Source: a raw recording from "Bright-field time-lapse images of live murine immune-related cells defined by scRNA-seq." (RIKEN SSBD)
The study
The depositors filmed single live mouse cells, then isolated each with an automated cell picker and profiled it by single-cell RNA sequencing, which gave its type. One set covers three cell lines (T cell, leukemia, hematopoietic progenitor); the other covers primary blood CD4+ T, CD8+ T and B cells.

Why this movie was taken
It is one of many single-cell recordings linking label-free images to sequencing-defined type. This cell was assigned to the hematopoietic progenitor line; the three lines were imaged as a mixture (inferred from the file name). Greyscale bright field, Nikon Ti2-E, 20x objective, one focal plane. There is no reporter: brightness is optical contrast and depends on focus. 30 frames, 1 min apart, 0 to 29 min. The field is a 32 x 32 µm crop, enlarged 4x to 0.08 µm per pixel, with fixed contrast and no frames dropped or averaged. The crop appears re-centred on the cell in each frame (inferred), so travel cannot be read. No treatment, stimulus or control is recorded; medium, temperature and substrate are unknown.

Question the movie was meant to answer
None is stated for this file; neutrally, what do this cell's outline, size and internal texture look like over 29 min, and do they change?

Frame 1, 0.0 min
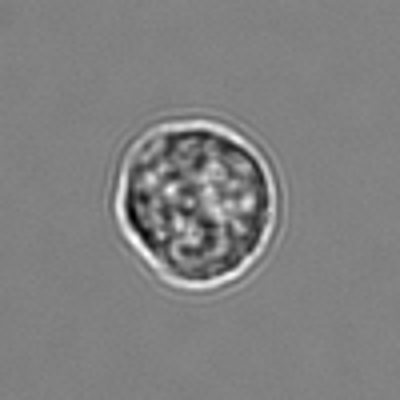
A single mouse hematopoietic progenitor-line cell, typed by sequencing after filming, sits alone and rounded, about 13 µm across. Progenitors of this kind typically grow in suspension, with a large nucleus in a thin cytoplasm packed with ribosomes, mitochondria and vesicles. An actin-myosin cortex beneath the plasma membrane sets their shape: even cortical tension against internal pressure makes a sphere, while local loosening or actin assembly produces bulges, blebs or ruffles.

The cell appears intact, because its boundary is sharp and continuous and its interior is strongly textured, without the collapse or ghost-like clearing expected after lysis. It is not perfectly round: one flank is flattened, with blunt corners at either end, so the cortex is probably pulling unevenly or has recently been remodelled. No lamellipodium, uropod or cleavage furrow is visible. The grains and the curved, ring-like feature near one margin could be mitochondria, vesicles or folds of the nuclear edge; without a label, I cannot assign them, nor can I outline the nucleus or judge cell-cycle stage.

With no recorded stimulus, the next 29 minutes probe baseline behaviour: whether the cortex holds this shape or keeps remodelling it, and whether the organelles rearrange. Texture changes must be read cautiously, since cell rotation or a focus shift would also alter them.

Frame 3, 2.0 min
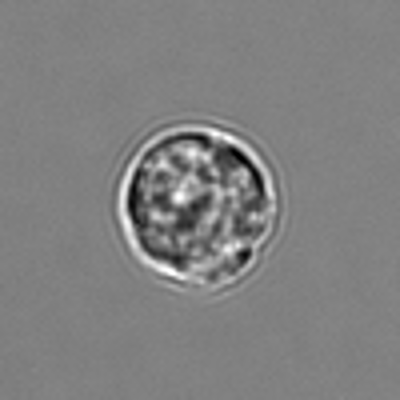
The progenitor keeps remodelling its cortex, so its outline changes within a minute. At 1 min the shape is more angular: a second flattened side has formed, separated from the first by a short curved stretch with a blunt corner. By 2 min the newer side has rounded out and the original flat flank has softened without disappearing, while the flank across from the newer side has gained a sharp notch beside a shallow, thin-rimmed lobe. Cortical tension therefore probably shifts around part of the cell within a minute, through turnover of actin and myosin II. The lobe could be a small bleb, where pressure pushes out weakened cortex, or an actin-driven ruffle; the notch would then be its edge or a local contraction. One frame per minute cannot separate these, and rolling of the cell could also bring a pre-existing fold into view.

The ring-like feature and its surrounding grains are still partly recognisable at 1 min but not at 2 min, consistent with organelle movement, rolling or a focus change in the second minute. The slightly smaller outline is too small a change to show volume loss. The notch is one-sided, so it is not evidence of a cleavage furrow.

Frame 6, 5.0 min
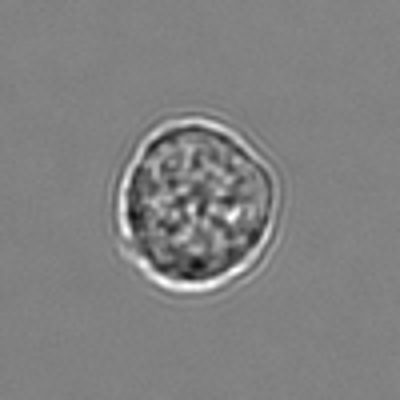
The progenitor smooths out its notch and lobe within a minute, then deforms elsewhere, so its cortex looks continuously active without settling on a front or rear. By 3 min the boundary is closed and smooth again, although the flank that was flat at the start is still, or again, nearly straight. This favours a short-lived bleb or ruffle over a fixed fold, although rolling could also have hidden the feature. In other cells, a bleb expands for 10-30 s and is then drawn back over 1-2 min as an actin cortex reforms inside it and contracts, probably through myosin (PMC4632591); a small bleb here would fit the fast end of that range.

The cell then narrows toward one end at 4 min. By 5 min it is slightly elongated, with a blunt shoulder and, on another flank, a tiny faint lip where the rim is interrupted. The lip may be a new small protrusion, but one frame cannot establish that. Uneven cortical tension probably redistributes cytoplasm at near-constant volume, since the small size differences show no clear swelling or shrinkage.

The organelle grains change pattern every minute, too quickly to track at this sampling, and the loss of the dark crescents beneath the membrane may partly reflect focus.

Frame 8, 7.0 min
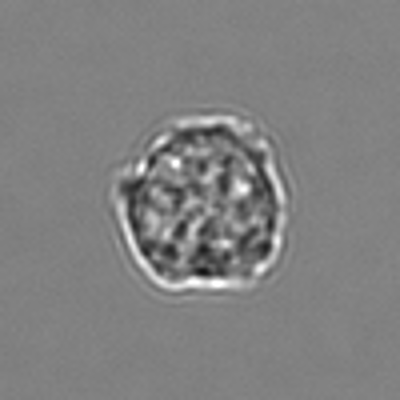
The progenitor's surface activity steps up from gentle shape changes to larger, short-lived protrusions. At 6 min it pushes out a broad, thin lobe on the flank that carried the blunt shoulder, and the sharp rim there gives way to a faint, grainy edge. By 7 min this lobe is gone. A small pointed fold now stands on the opposite flank, the rim is broken and doubled along another stretch, and one side has flattened.

A fresh bleb is usually smooth and rounded, so the ragged, textured lobe looks more like an actin-driven ruffle or thin lamella, although defocus could roughen its edge. Branched actin probably assembles locally and collapses within about a minute, while myosin II pulls in elsewhere. No side keeps the lead, so the cell has not polarised stably. Rolling could still move a fold around the outline.

A ring-like feature appears inside at 6 min and is lost by 7 min; its identity remains unknown. The cell body keeps its size and texture, which argues against lysis.

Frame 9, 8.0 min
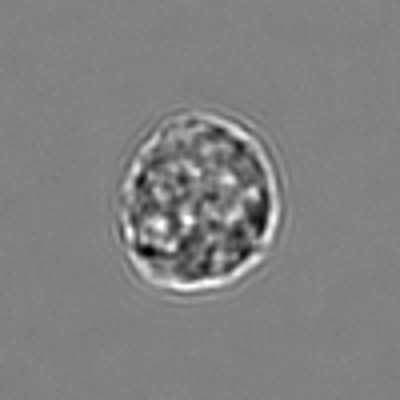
The progenitor withdraws its surface folds and returns to a compact, slightly egg-shaped form, so the burst of activity at 6-7 min was transient. The pointed fold is gone, the doubled stretch of rim is now a single smooth arc, and the flattened side bulges gently outward. Probably the actin supporting the folds disassembled while cortical tension drew the slack membrane back against the cell body. Rolling could also have carried a fold out of view, but losing all three features at once fits better with general smoothing.

The cortex is still not uniform: the rim is thin and patchy along the flank that bore the fold, and a blunt corner remains on the opposite side. The narrowed end resembles the brief narrowing at 4 min, so it is not yet evidence of polarity. Dark patches now lie under the membrane on both flanks; they could be displaced organelles, thicker cytoplasm or a focus effect. The slight lengthening comes with slight narrowing, which suggests reshaping without clear volume change.

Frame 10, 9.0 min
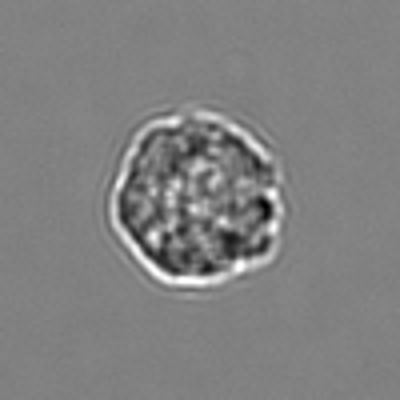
The progenitor breaks its brief smoothness and shifts its surface activity to the opposite flank. The side that was an even arc at 8 min is now scalloped into two or three shallow, thin-rimmed lobes about 1-2 µm wide, with bright points at the creases between them. The formerly patchy flank has become a continuous, firm edge between blunt corners. Probably the cortex has reassembled and tightened there, while on the lobed side either small blebs push through weakened cortex or actin raises low ruffles; the creases would be places still held in. Rolling could also have swapped the two sides, though the lobes do not simply match the earlier patchy rim.

The cell is rounder because it has widened by about 1 µm while its longest diameter hardly changed, so the egg shape was not lasting polarity. Its outline area therefore rises by about a tenth; the lobes, flattening onto the substrate or a focus shift could account for that without water uptake. A dark patch behind the lobes may be displaced cytoplasm or organelles, or an optical effect of the folded surface.

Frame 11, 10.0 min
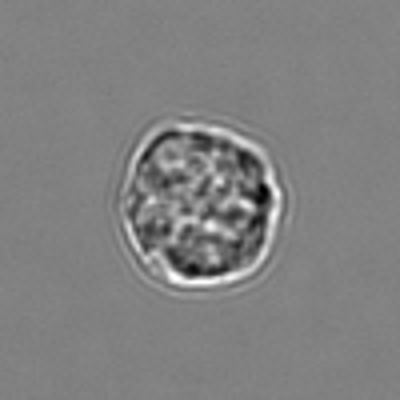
The progenitor pulls in its row of lobes within a minute and opens a new small disturbance on the opposite flank, so surface activity again switches sides. The scalloped stretch is now one continuous edge with a single blunt corner, and its bright creases are gone. Probably cortical actin re-formed beneath the lobes and myosin II drew them in, although collapsing ruffles would look similar.

The firm edge opposite, which I took to be tightened cortex, now has a notch where the rim steps inward, with a faint lip outside it. This could be a tiny bleb or fold, so any tightening there was brief or local. Rolling remains possible. A dark patch still lies beneath the formerly lobed flank; if it is the same one, the lobes alone did not create it, and the cell has not rolled far.

The outline is about 1 µm narrower in both directions. Lobe retraction, a taller, rounder cell or a focus shift could explain this without water loss.

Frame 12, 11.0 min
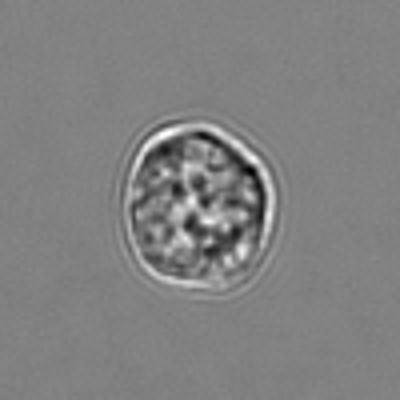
The progenitor closes its notch within a minute while its surface loosens along the neighbouring stretch, where the previously firm edge gives way to a low, faint-rimmed bulge filled with grainy texture. Cortical actin probably re-formed or tightened at the notch, and the cortex weakened or actin assembled next to it. The faint, textured edge resembles the 6 min lobe in being more ruffle-like than a clean bleb, but it is smaller, and defocus could soften it.

On the opposite side, the corner and its dark patch sit slightly further round the outline, beside a flatter edge, and the dark material now forms a thin band under the membrane. The corner and the disturbed edge both shift the same way round, so partial rolling may contribute; their unequal shifts mean that rigid rotation in this plane alone does not explain both. The cell is slightly longer and narrower, consistent with reshaping at steady volume, and the cell body remains intact.

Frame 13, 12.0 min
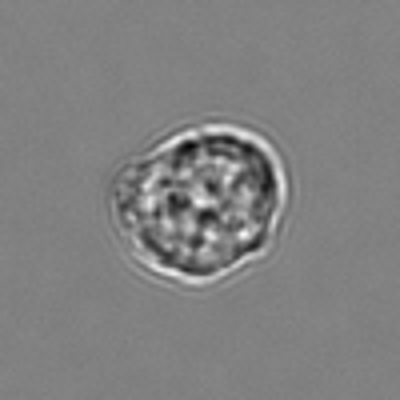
The progenitor pushes out its largest protrusion since 6 min: a faint-rimmed, grainy lobe about 2 µm long and 5-6 µm wide, on a flank that was smooth a minute ago. The edge dips inward slightly on one side of its base. The low bulge seen at 11 min is gone, and a firm rim now runs there, with a shallow dent and small corner nearby. Probably the cortex tightened over most of the surface while it weakened, or actin assembled, at the lobe. Rolling could have carried the old bulge round, but the lobe is larger, so it would also have had to grow.

The texture reaching into the lobe suggests cytoplasm or small organelles entered it, or a ruffled surface. A fresh bleb usually starts clear, though one minute may be enough for it to fill. The cell lengthens toward the lobe and shortens across it, so reshaping without clear volume change is sufficient. This could become a leading edge, but the 6 min lobe collapsed within a minute, so polarity is unproven.

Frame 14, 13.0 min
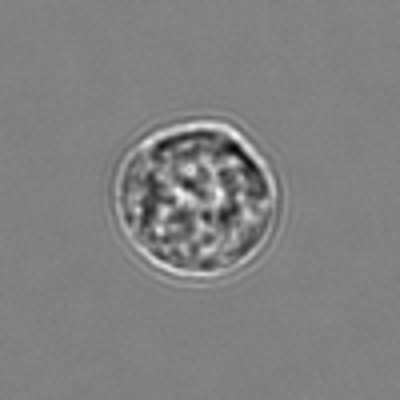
The progenitor takes its largest lobe back into a nearly round outline within a minute, so the lobe did not become a leading edge. The narrowing at its base has gone, and the shallow dent and corner across the cell have smoothed out as well. Cortical actin probably re-formed under the lobe and myosin II evened out tension, as in bleb retraction, though a collapsing ruffle could end the same way. Rolling could have turned the lobe toward or away from the viewer.

The lobe's flank keeps a thinner rim, with a paler strip about 1-2 µm wide between it and darker grains inside. This may be organelle-poor cytoplasm left as the lobe broadened and merged with the body, or a focus effect.

The cell shortens by about 1 µm along the lobe's axis and changes little across it, which lobe withdrawal could explain without water loss. A new flattened stretch, backed by a dark band under the membrane, shows that its shape is still not uniform.

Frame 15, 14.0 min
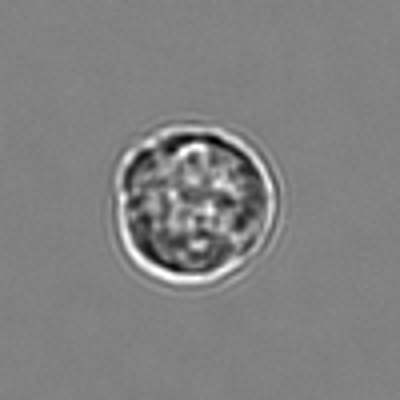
The progenitor raises a new shallow lobe on the flank that had just taken back its large one, so that side probably stayed weaker or more active after withdrawal. The lobe is about 4-5 µm wide but stands out much less than at 12 min, and bright creases pin it at both ends, as in the scalloped edge at 9 min. Probably pressure lifts a patch of loosened cortex between firmer attachment points, although a low actin ruffle or rolling could look similar. The flattened stretch has rounded out, and a small inward step now lies across the cell from the lobe.

The pale strip beneath the lobed flank has given way to a dark crescent, which weakens my suggestion of lasting organelle-poor cytoplasm. A bright arc also appears just inside the dark band on the neighbouring side; it could be a vesicle edge, nuclear contour or surface fold. The rim and crescents have strengthened around much of the cell, so a focus change probably contributes. Overall size is almost unchanged, arguing for reshaping without clear volume change.

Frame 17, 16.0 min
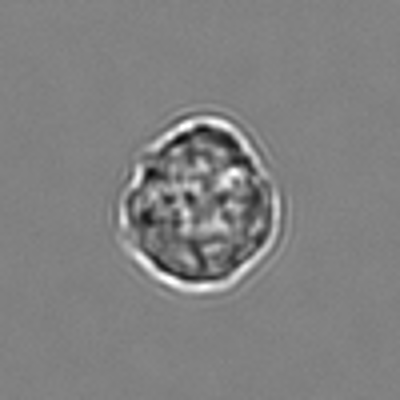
The progenitor elongates by building a broad bulge beside the shallow lobe of 14 min, and this time the deformation lasts into a second frame. At 15 min the bulge rises next to a concave saddle near the lobe's former crease, while the opposite pole becomes bluntly pointed. By 16 min it is a tapered cap with a step at each shoulder, and a small faint tip projects from the lower part of one flank.

Probably cortical tension at the shoulders squeezes cytoplasm toward a softer end. Actin assembly in the cap is also possible, but its firm, smooth rim looks less ruffle-like than the lobes at 6 and 12 min. The cell lengthens by about 1-1.5 µm with little change in maximum width, but its tapered end means volume need not have increased.

The paired steps are shallow and uneven, so they do not establish a cleavage furrow. The grains stay partly recognisable from 14 to 16 min, allowing for modest turning in the plane, so much the same face of the cell probably remains in view. That makes real lengthening more likely than a roll into a longer profile, although some tilt cannot be excluded. Two minutes hint at a longer-lived axis, not yet stable polarity, and the bright arc cannot be followed.

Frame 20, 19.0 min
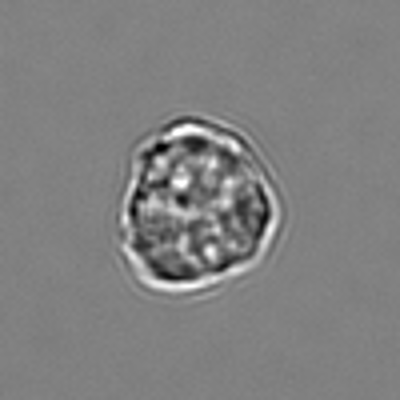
The progenitor gives up the longer axis hinted at by 16 min but keeps deforming around the same end. By 17 min the tapered cap and its shoulders merge into a rounder body, leaving a pale, grainy strip under the cap's rim, while a corner and shallow dent form elsewhere. At 18 min a ragged, faint-rimmed lobe, roughly 5-6 µm wide, appears beside the former cap, with a tiny projection near its margin. By 19 min the projection is gone and the lobe has collapsed, leaving a flatter edge between blunt corners.

The lobe's texture favours an actin ruffle or thin sheet, as at 6 min. A bright edge crosses part of its base, perhaps the thicker body's boundary or cortex left behind by a bleb. Between 18 and 19 min the internal grains match best after a turn of about 20° in the plane, so the cell turned a little, but much the same face stayed in view. The lobe was therefore probably withdrawn, by actin disassembly or renewed contraction, rather than carried out of sight.

Repeated activity here suggests a locally soft or actin-rich cortex, though rolling before 18 min could have presented different patches. Overall dimensions barely differ from 16 min, so reshaping needs no clear volume change.

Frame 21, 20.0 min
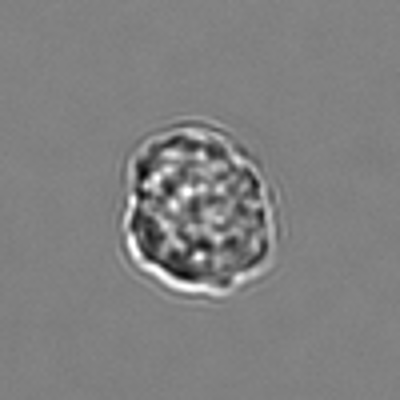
The progenitor replaces one flat-sided shape with several small inward dents, so its cortex is now uneven around much of the outline rather than at one dominant lobe. The long flat edge of 19 min breaks into two shallow arcs meeting at a crease. The corner next to it is lost as that flank straightens, and further dents appear on the opposite flank and beside a small blunt bump at one pole. Probably myosin II pulls in scattered patches while the cortex between them yields slightly. Low ruffles or small blebs separated by attached cortex could look the same, and rolling could bring existing folds into profile.

The dents are shallow, irregularly spaced and not aligned as a pair, so they do not indicate a furrow. The cell narrows by about 0.5-1 µm with little change in length, too little to show volume loss. Its grains keep about the same size and density but are rearranged beyond recognition, as organelle movement, rolling or a different focal level would each produce. The continuous boundary still argues for an intact cell.

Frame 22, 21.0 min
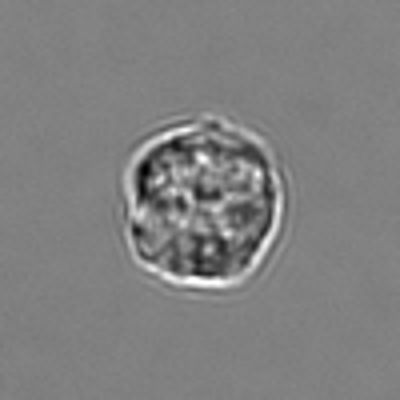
The progenitor relaxes most of its scattered dents into a rounder outline, so the uneven pulling at 20 min lasted about a minute over most of the surface. The two arcs and their crease have merged into one smooth edge, and the blunt bump at one pole has flattened. Cortical tension has probably evened out as actin and myosin II turned over, letting cytoplasm spread sideways. The cell widens by about 1 µm while its main body shortens, so no volume gain is needed.

At the opposite pole, the rim breaks at a new tip, about 2 µm wide and under 1 µm tall, with thin bright lines just inside it. This may be a tiny bleb or ruffle, with the lines marking folded membrane or the cell body's edge.

One flank keeps its shallow dent and the dark patch beside it. Both stay in nearly the same place, which makes a large roll less likely here and suggests that contraction or attachment persists locally. The remaining grains cannot be matched between frames.

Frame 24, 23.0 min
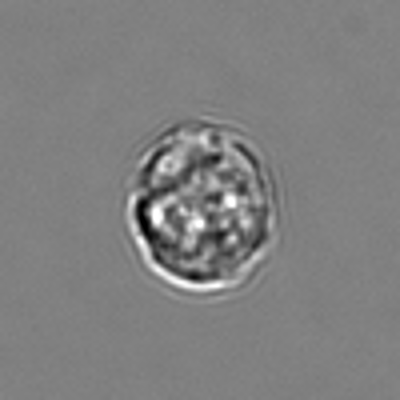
The progenitor builds the tiny tip of 21 min into a real protrusion, then spreads it into a broad, thin-edged cap, so activity stays at one pole for three frames. At 22 min the pole carries a smooth, blunt bulge about 2 µm tall with concave flanks and grains reaching into it, while a step and a low lobe interrupt the opposite pole. Pressure has probably pushed cytoplasm through a soft patch of cortex; the firm rim looks less ruffle-like than the lobe at 18 min.

By 23 min the peak is gone. A faint-rimmed cap now begins at a step on one flank, and a dark oblique band separates part of it from the body. The band could be cortex left behind by a bleb, the edge of the thicker body, or a fold; stronger internal contrast suggests a focus change or tilting too. The cell lengthens by about 1 µm, then shortens by more than 1 µm and narrows by about 1.5 µm, giving the smallest outline so far. With a focus change in the same step, a taller or tilted cell would look the same, so this does not establish volume loss. The unpaired step and oblique band are not evidence of division.

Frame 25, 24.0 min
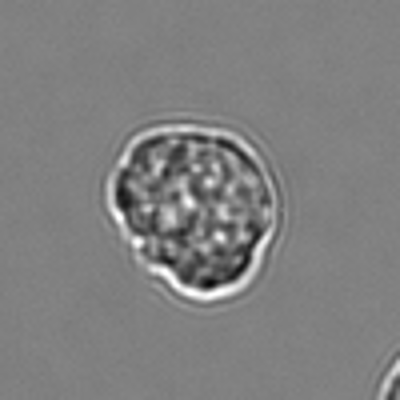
The progenitor absorbs its broad cap and shifts deformation to the opposite pole, ending the three-frame run of activity at one end. The cap's faint edge and oblique band have given way to a firm, continuous rim, so the band was probably a passing fold, bleb boundary or tilted edge. The opposite pole now carries a blunt, firm-rimmed lobe about 6-7 µm wide, with a concave flank on each side. Cortical tension probably pulls in at these flanks and drives grainy cytoplasm into a softer region between them. Rolling could contribute. The indentations are unequal and far from the cell's middle, so they do not establish a cleavage furrow.

One flank also gains a shallow bulge and a bright crease. The cell widens by about 2.5 µm and its longest diameter grows by about 1 µm, so its outline area rises by roughly a quarter in one minute. Because this rebounds from the unusually small outline of 23 min, flattening, reorientation or the evident focus change is more likely than swelling, though one focal plane cannot settle it.

Another cell's edge enters the field, but no contact is visible, and re-centring hides which cell moved.

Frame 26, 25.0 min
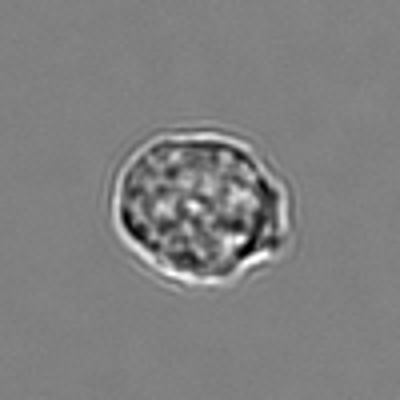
The progenitor takes back its polar lobe and raises a thin cap on the neighbouring flank, just past the lobe's former concave shoulder, so softness in the cortex has shifted around the cell again. The cap is about 6 µm wide and 2 µm tall, with a faint outer edge and a sharp notch at one end of its base. A curved dark band continues the body's contour beneath it, and coarse grains mostly stop there.

That arrangement favours a bleb more than the ragged lobes at 6 and 18 min did: membrane probably lifted off the cortex, letting in fluid cytoplasm while the old cortex held organelles back. The angular, uneven rim still allows a ruffle or thin sheet, and the band could be the edge of the thicker body.

The opposite flank loses its dents and bright crease, probably as tension evens out there. The cell shortens by nearly 2 µm along the former lobe's axis and lengthens slightly toward the cap; lobe withdrawal, rolling or focus could explain this without water loss. The other cell has left the field.

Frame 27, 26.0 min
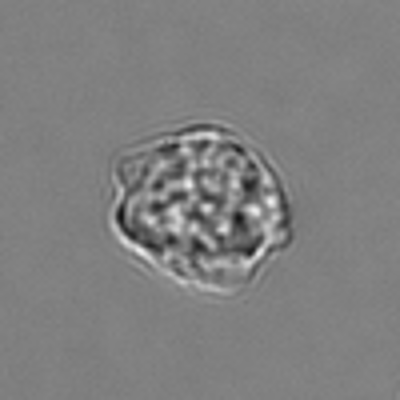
The progenitor now deforms at several places at once instead of passing one protrusion around its surface. The notch beside the 25 min cap stays in nearly the same place, making a large in-plane roll less likely, while a pale, smooth lobe about 6 µm wide and 2 µm tall rises just past it. Coarse grains mostly stop at the lobe's base, so it is probably a bleb of organelle-poor cytoplasm beyond the older cortex. Across the cell, a thin, angular lobe with faint internal lines looks more like a ruffle or folded sheet.

The earlier cap has merged into a smoother flank, leaving a small knob at the notch. Its dark boundary is gone and bright grains now lie near the edge, as expected if the old cortex broke down and organelles moved in, although the weaker rim and finer texture also indicate a focus change.

The cell is about 1 µm longer along the axis through the new pale lobe, which protrusion explains without swelling. The unpaired notch still does not indicate division.

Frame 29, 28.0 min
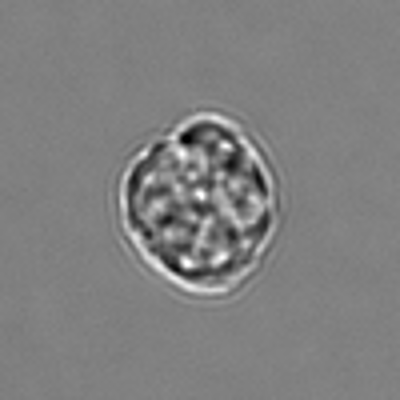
The progenitor ends its multi-site activity by drawing in every protrusion within a minute, then pushes out a single cap. At 27 min the pale lobe, the angular lobe and the notch with its knob are all gone, leaving a nearly round body with only slight scalloping. Probably cortical actin re-formed and contracted beneath the blebs while any ruffles disassembled. Rolling alone would not easily hide them all.

By 28 min a firm-rimmed cap about 5 µm wide rises on the flank opposite the former pale lobe, with a sharp step at one side of its base. Grains already reach into it, so pressure has probably squeezed cytoplasm through a softer patch of cortex; its smooth edge looks less like a ruffle. The step is one-sided, not a furrow.

The cell narrows by nearly 2 µm over the interval and lengthens by about 1 µm toward the new cap. Withdrawal of the old lobes and growth of the cap explain much of this, and the firmer rim suggests a focus change too, so volume loss is unproven. The neighbour reappears briefly without visible contact.

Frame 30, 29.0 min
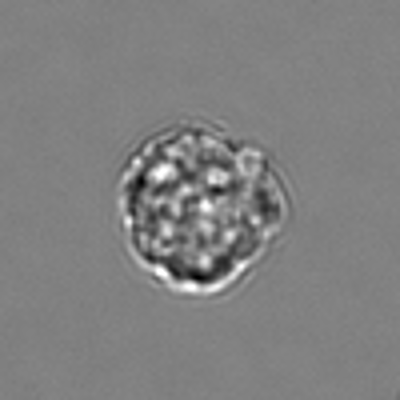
The progenitor loses its 28 min cap within a minute and ends the recording still deforming. A faint-rimmed lobe about 7 µm wide but only 1-1.5 µm tall now rises on the neighbouring flank, with a notch and a small ring-like knob at one end of its base. The cap was probably drawn in by renewed cortical contraction as softer cortex yielded beside it. Because cap and lobe each have an indentation on the same side, however, rolling could instead have carried one protrusion round; the grains cannot be matched between the two frames to decide this. The knob could be a tiny bleb, a fold or a vesicle near the membrane.

The pole across from the former cap is pinched by two bright creases flanking a shallow bulge, while the rim elsewhere has faded, so tilt or focus contributes. The creases do not form an equatorial furrow.

The cell shortens and widens by about 1 µm each, again needing no volume change. Over 29 min, it remained intact, repeatedly reshaping its surface without visible division or stable polarity.

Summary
This hematopoietic progenitor-line cell behaves as a pressurised body held in by a contractile cortex that is probably actin and myosin II. Where the cortex weakens or actin assembles, the surface bulges; as it re-forms and contracts, the bulge is withdrawn. The cell began nearly round with one flattened flank (0 min), then made small notches and lobes (2-5 min). Larger protrusions followed: a ragged lobe at 6 min, scalloping at 9 min, and a large lobe at 12 min that was gone by 13 min. After a calmer, rounder stage (13-14 min), it elongated at 15-16 min, lost that axis by 17 min, and produced another ragged lobe at 18 min. From 21 to 23 min, activity stayed at one pole, then moved through several sites. Every protrusion was withdrawn by 27 min, but new ones rose at 28 and 29 min. The cell stayed intact, with no visible division, contact or stable polarity. The molecular steps are inferred.

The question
The movie answers the question partly. The outline clearly changes: compare the nearly round cell at 0 and 14 min with the scalloped flank at 9 min, the cap at 23 min and the lobe and knob at 29 min. Size shows no sustained trend: the cell stays roughly 12-15 µm across, and outline area scatters by about 6%. The sharpest swing, a shrinkage at 23 min and rebound at 24 min, coincides with a focus or tilt change, and one focal plane cannot establish constant volume. Internal texture keeps a steady grain size and density, but the arrangement is usually unrecognisable a minute later. Allowing for turning in the plane, it matches better than chance in only 5 of 29 steps (0-1, 9-10, 14-16 and 18-19 min), against 21 of 29 for a T cell-line cell filmed the same way. Simple in-plane turning therefore does not explain the change; organelle movement, rolling out of the plane and focus remain. Three other progenitor-line cells differ widely: one also stays rounded with small shifting bumps, one alternates between indented, elongated and round, and one carries large lobes that last many minutes. Surface remodelling is thus shared by these cells, but four cannot show which form is typical.

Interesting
First, most protrusions last only about one frame, and new ones often rise beside the previous site (24-26 min). Withdrawal may shift pressure or weakness to neighbouring cortex. Brief life fits blebs in other cells, which expand for 10-30 s and retract over 1-2 min (PMC4632591). I am confident they are brief, but unsure of the succession because of rolling. Imaging every 1-2 seconds with labelled actin and myosin II, with and without myosin inhibition, would test it.

Second, some protrusions are smooth and exclude coarse grains (25-26 min), while others are ragged (6, 18 min). The cell may make both blebs and actin ruffles; confidence is moderate to low. Membrane and actin labels would show whether actin is initially absent from the smooth lobes, and Arp2/3 inhibition should reduce ruffles more than blebs.

Third, activity persisted at one pole for three frames (21-23 min) without lasting polarity. This could be a failed attempt to form a front, or chance; confidence is low. Longer three-dimensional imaging with a fixed-position reference and a polarity reporter, with and without chemokine, would distinguish these.

